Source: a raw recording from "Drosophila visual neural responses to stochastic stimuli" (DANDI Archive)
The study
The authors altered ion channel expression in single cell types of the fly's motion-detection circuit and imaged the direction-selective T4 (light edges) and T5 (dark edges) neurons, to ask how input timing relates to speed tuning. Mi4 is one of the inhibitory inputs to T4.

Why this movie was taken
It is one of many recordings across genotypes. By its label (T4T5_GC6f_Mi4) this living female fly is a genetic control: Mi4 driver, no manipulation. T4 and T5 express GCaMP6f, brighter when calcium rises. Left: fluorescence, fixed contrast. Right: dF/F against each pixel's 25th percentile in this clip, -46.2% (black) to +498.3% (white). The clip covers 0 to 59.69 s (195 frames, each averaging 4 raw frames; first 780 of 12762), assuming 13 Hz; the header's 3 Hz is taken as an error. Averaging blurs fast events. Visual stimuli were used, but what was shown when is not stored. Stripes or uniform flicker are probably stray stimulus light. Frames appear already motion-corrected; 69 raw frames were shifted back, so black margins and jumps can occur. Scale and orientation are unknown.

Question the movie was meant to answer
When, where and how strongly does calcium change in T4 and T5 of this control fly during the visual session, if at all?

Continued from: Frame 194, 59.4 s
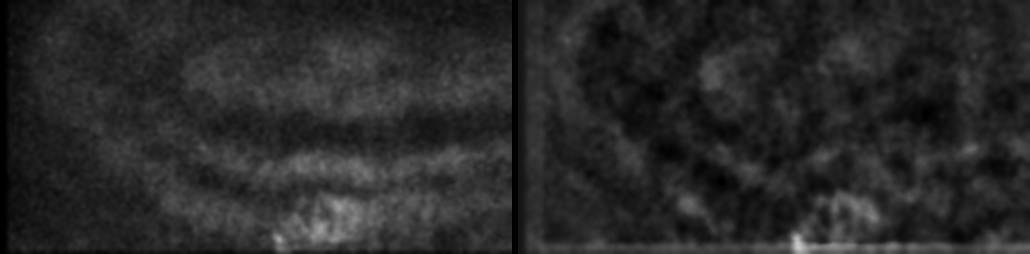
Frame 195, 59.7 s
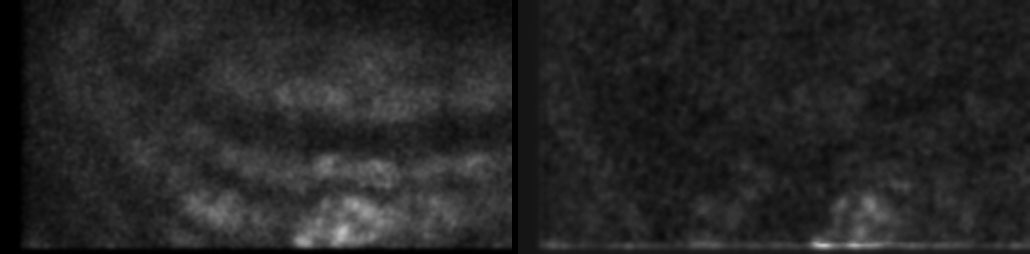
T4/T5 activity is now confined almost entirely to the outer-layer cluster, with the other visible layers near rest. The widespread rise at 59.4 s disappears within 0.3 s as the layers regain their usual position, faster than GCaMP6f would normally clear a broad response. That confirms it was mostly displacement. The cluster stays bright in raw signal and moderately raised in dF/F after realignment, so its terminals probably still hold elevated calcium from local drive; the very high dF/F along the cut edge of the field is an alignment effect.

The clip ends before a fifth travelling wave, although the return of the 8–10 s pattern suggests that the stimulus sequence has begun again. Across the minute, this control shows four strong bursts, near 12, 24.5, 34 and 45.5 s, strongest at the curved edge and, in the fourth, the innermost layer, where dF/F reaches the +500% limit of the scale. The first two run down the curve; the last two run along the innermost layer and up it. This fits edges moving in two opposite directions, and the same timing in another control fly makes visual drive very likely. Without stimulus times the clip cannot give speed tuning or show Mi4's contribution.

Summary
T4 and T5 compare differently timed inputs from neighbouring columns, then send direction-tuned signals to four lobula plate layers. Here GCaMP6f reports calcium in three clear layers and a fainter fourth band, probably all terminals, though dendrites are possible in the fourth. One local stretch was active at 0 s and had faded by 2.5 s, and the array was quiet from 3.7 to 7.7 s. Strong bursts then came near 12, 24.5, 34 and 45.5 s. In each, activity passed between neighbouring varicosities over a few hundred milliseconds, with recovery behind it. The first two waves ran down the curved edge; the third and fourth ran along the innermost layer toward the edge and then up it. This fits motion crossing successive receptive fields in two opposite directions. Slower, local activity lay between the waves: innermost at 14.5–19 s, middle at 27–28 s, middle and fourth band at 34–38 s, and several layers at 49–51 s. The array was quietest near 32 s and at 53–55 s. From 57 s the pattern seen at 8–9.5 s returned, leaving an outer-layer cluster raised at 59.7 s. Image displacement, especially near 33.8 and 59.4 s, distorted some amplitudes.

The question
Partly answered. Calcium clearly changes, in four strong bursts with weaker local responses between them. The strongest are at the curved edge and, in the fourth burst, the innermost layer, where dF/F reaches the +500% limit of the scale; away from the edge the middle layer is mostly weaker. The best evidence is fixed varicosities brightening in order at 12.0–13.2, 24.3–24.9 and 45.5–46.8 s, with near-flat baselines at 32.0 and 53–55 s. A second control fly in nearly the same plane shows the same bursts at the same times (space-time correlation 0.58 at zero lag, at most 0.12 at lags of 2.5 s or more), so they are very probably visual. Amplitudes are less certain at 33.5–34.5 and 59.1–59.4 s because of displacement, and averaging blurs fast peaks. T4 cannot be separated from T5, nor responses assigned to stimuli. One control clip cannot give speed tuning or show Mi4's contribution.

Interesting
1. The third and fourth waves run opposite to the first two; I am confident of this. Diffuse background rises around the first and third and falls around or soon after the second and fourth, here and broadly in other flies of the study. A guess is bright edges driving T4, then dark edges driving T5, in each direction. T4 is known to prefer brightening and T5 darkening edges (PMC5582866). Logged edges with T4-only and T5-only drivers would test it.

2. The 8–9.5 s pattern returns 48.6 s later in this fly and in the second control, so the stimulus sequence probably repeats with that period. Confidence is moderate, from one repeat per fly. Later parts of the same recordings could confirm it and would allow responses to be averaged without stimulus logs.

3. Thin gap-crossing processes and a strand outside the curve appear during bursts, with a similar strand in the second control. They may be axons carrying calcium signals, or the fly may move each time it sees motion; movement might also inflate dF/F. Adding a calcium-insensitive red marker and filming the legs would separate these.

